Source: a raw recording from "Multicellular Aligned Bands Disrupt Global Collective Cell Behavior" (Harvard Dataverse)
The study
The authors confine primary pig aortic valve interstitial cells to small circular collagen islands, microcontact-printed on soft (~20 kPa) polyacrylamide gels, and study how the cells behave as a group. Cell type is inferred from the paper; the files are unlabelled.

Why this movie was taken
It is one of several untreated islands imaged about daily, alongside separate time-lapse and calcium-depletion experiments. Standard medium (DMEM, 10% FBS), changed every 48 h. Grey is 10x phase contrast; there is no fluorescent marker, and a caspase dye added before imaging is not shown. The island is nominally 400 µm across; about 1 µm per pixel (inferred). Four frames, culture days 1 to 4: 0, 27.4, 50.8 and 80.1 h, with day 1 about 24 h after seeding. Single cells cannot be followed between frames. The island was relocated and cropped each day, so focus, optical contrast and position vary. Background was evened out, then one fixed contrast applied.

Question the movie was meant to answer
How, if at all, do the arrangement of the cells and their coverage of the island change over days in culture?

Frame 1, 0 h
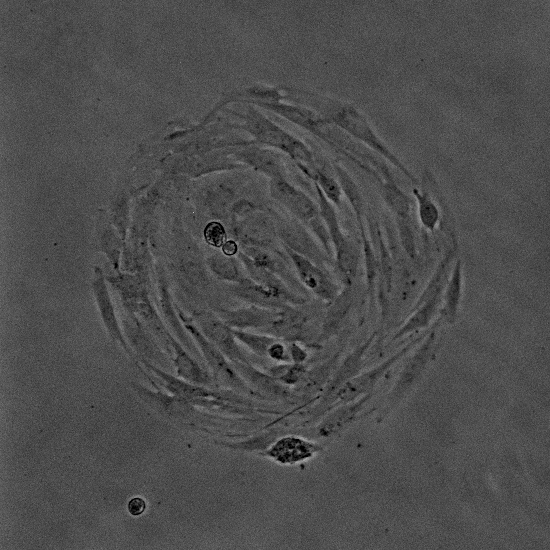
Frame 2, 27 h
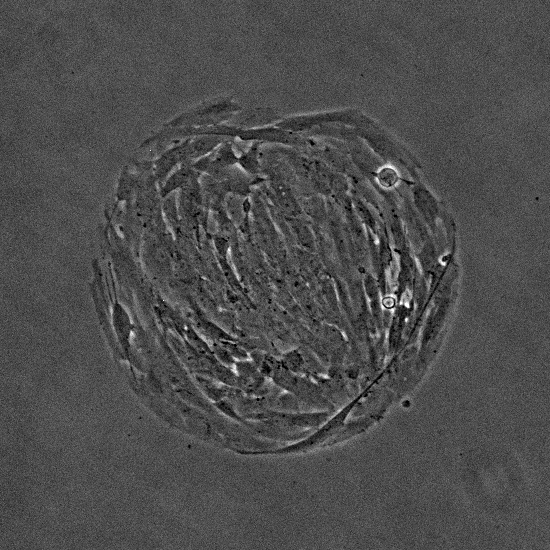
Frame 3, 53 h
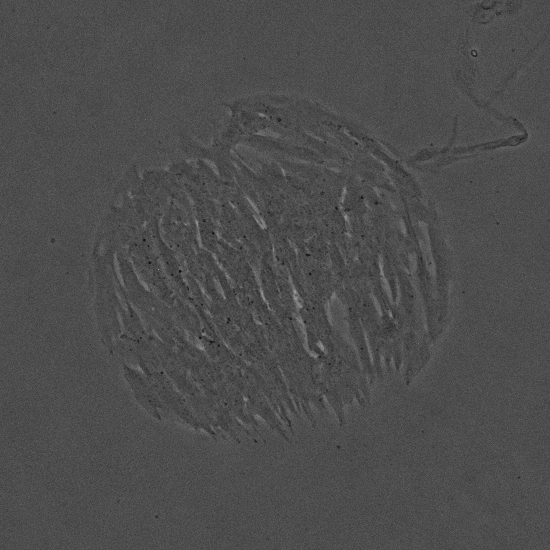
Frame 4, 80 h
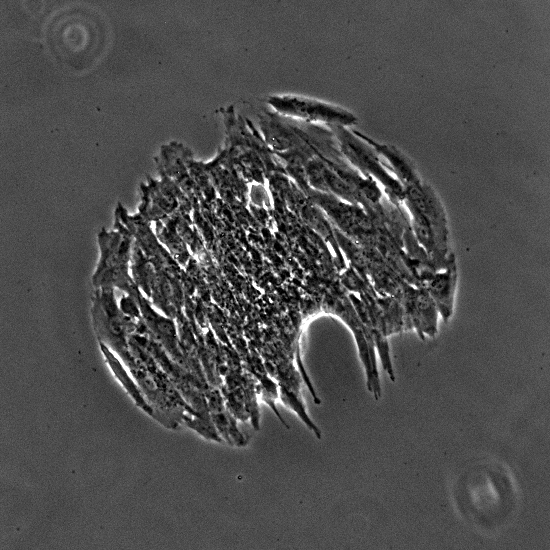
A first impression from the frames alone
The sheet loses its edge at the ends of the cell axis while the flanks hold. Seen: at 27 h the margin is nearly complete. By the third visit (50.8 h; label 53 h) the lower/lower-right and upper-left arcs have drawn in and end in cell tips. At 80 h the same arcs carry the bay and the scallops, while the upper-right and lower-left flanks still reach about the original outline with tangential cells. Established: contractile spindle cells pull mostly along their long axis. Inference: tension adds up along coaligned cells and overloads the end adhesions, so the alignment axis may predict where the sheet will peel. A locally weak collagen print at both ends is an alternative. One island cannot establish the link.

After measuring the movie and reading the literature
Cell island shrinks along its cells' shared axis
On one round patch of pig heart-valve cells, the sheet pulled back mainly at the two ends of the direction its cells pointed while its width across stayed the same; of three patches that lost cover, two did so near their cells' axis and one did not, and a fourth patch lined up at least as strongly but stayed whole.

A round island of valve interstitial cells was almost fully covered at 27 h, with its interior cells sharing one axis (upper left to lower right) and tangential cells around the rim. By 51 h the margin at both ends of that axis ended in separate tips; by 80 h a deep bay and scallops sat there.

The observation holds for this island. Width along the day-2 axis fell from 346 to 309 to 282 px, while width across stayed at 350, 346 and 347. The shrinkage axis stayed within 2-12 degrees of the cell axis over all settings. Rim cells at the ends went from 11-14 degrees off tangential to 46-64; the flanks stayed at 9-15. Could faded contrast or masking have made this? Degrading the intact frame does shrink the measured width, but in this island mostly by shortening it across, the reverse of what is seen, and sharpening changes nothing, so the 80 h result stands. The 51 h widths of the other islands are less safe.

The generalisation is weak. Of three islands that lost cover, two did so near the cell axis: this one, and 24-1 (7 or 17 degrees off). 29-1 was 32-33 degrees off, and by day 4 only a ball of cells remained in view. Three random axes would do as well with probability 0.018 or 0.035, depending on how the cell axis is measured. 2-2 was aligned more coherently than the main island on day 3 (0.68 against 0.53) yet kept its margin to 80 h. Its rim also turned head-on at one end without loss, so I have withdrawn rim turning as the first step of failure. Alignment alone does not cause loss.

The best reading is contraction along the shared axis, loading the margin where cells meet it head-on. That is inferred. Force, collagen and cell death were not shown, so weak collagen at the ends or death of end rim cells remain possible, and daily visits cannot give the order of events.

The nearest paper I could open shows confined rat fibroblasts turning from circumferential to radial at the rim and retracting on soft substrates, all round the pattern; peeled aligned fibroblast sheets contract more along their axis. The source paper concerns aligned bands in these islands and has traction data with banding, but could not be opened. I recall, untested, that it reports band ends pulling hard enough to detach aggregates. What may be left is a measured, directional forecast from two islands, to be tested blind on many, with a collagen label and the caspase channel.

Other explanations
1. Weak or faded collagen at both ends, about 17%. Cannot be tested, since collagen is not shown. For: the upper-left margin was slightly incomplete on days 1-2. Against: the lower-right arc was covered on day 2, and a print fault need not follow the cell axis in 24-1. 
2. Rim cells at the ends died or detached first, for example at medium change, about 15%. The caspase dye is not shown. For: tangential rim cells vanish between visits. Against: rim loss alone does not explain a bay cutting deep into the sheet. 
3. Coincidence of direction, about 8%. For: three losing islands only, with 29-1 off axis. Against: the bay, the scallops and the width all agree in the main island. 
4. Alignment followed edge loss, below 3%: the main island's axis was already 120 degrees when its margin was nearly complete. 
5. Focus, contrast, cropping or masking, below 3% for the main island at 80 h. For the 51 h widths of 24-1 and 29-1 it is not excluded by the width measure: one blurred setting gave -59 along and -24 across in 24-1. The notches themselves are visible by eye.

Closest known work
Nearest paper opened: PMC8478414 (passages). Rat embryonic fibroblasts on circular patterns turn from circumferential at 24 h to radial at the boundary by 48 h, needing contractility and cell-cell adhesion, and retract on soft substrates. Same: tangential-to-head-on change and retraction. Different: around the whole rim, not at the two ends of a shared axis. What is left as new is only the directional version, in two islands. 
PMC13274700 (passages): aligned 3T3 sheets contract more along the director once peeled (0.70 against 0.49). Same: greater contraction along the cell axis. Different: peeling started by scalpel on PDMS. 
PMC13469578 (passages): model of hole formation at nematic defects. Different: interior holes, extensile model. 
PMC10334361 (source; tried, would not open): aligned bands in the same islands; band-end detachment recalled, unverified.

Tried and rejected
Circle fit to the outline: failed on several frames, not used. Registering the day-2 outline to later days: the fit slid by up to about 36 px and put too much loss at one end, not used. Convex-hull void angles: noisy, with a debris thread counted in frame 3 and off-axis voids in 24-1 (36 and 75 degrees) and 29-1; quoted only for the 80 h bay and scallop. Rim turning as the first step of failure: withdrawn, because 2-2 and 24-1 do not fit. Day 1 to day 2 comparison in the main island: 33-43 degrees off axis, but day-1 masks are patchy. 2-2 at day 3 shows a slight on-axis shortening (-7 to -11 px) and on day 4 widens across by 11-26 px with changed contrast; neither is read as biology. The degraded-contrast control ended in an error before reaching 2-2, so it covers three of four islands.

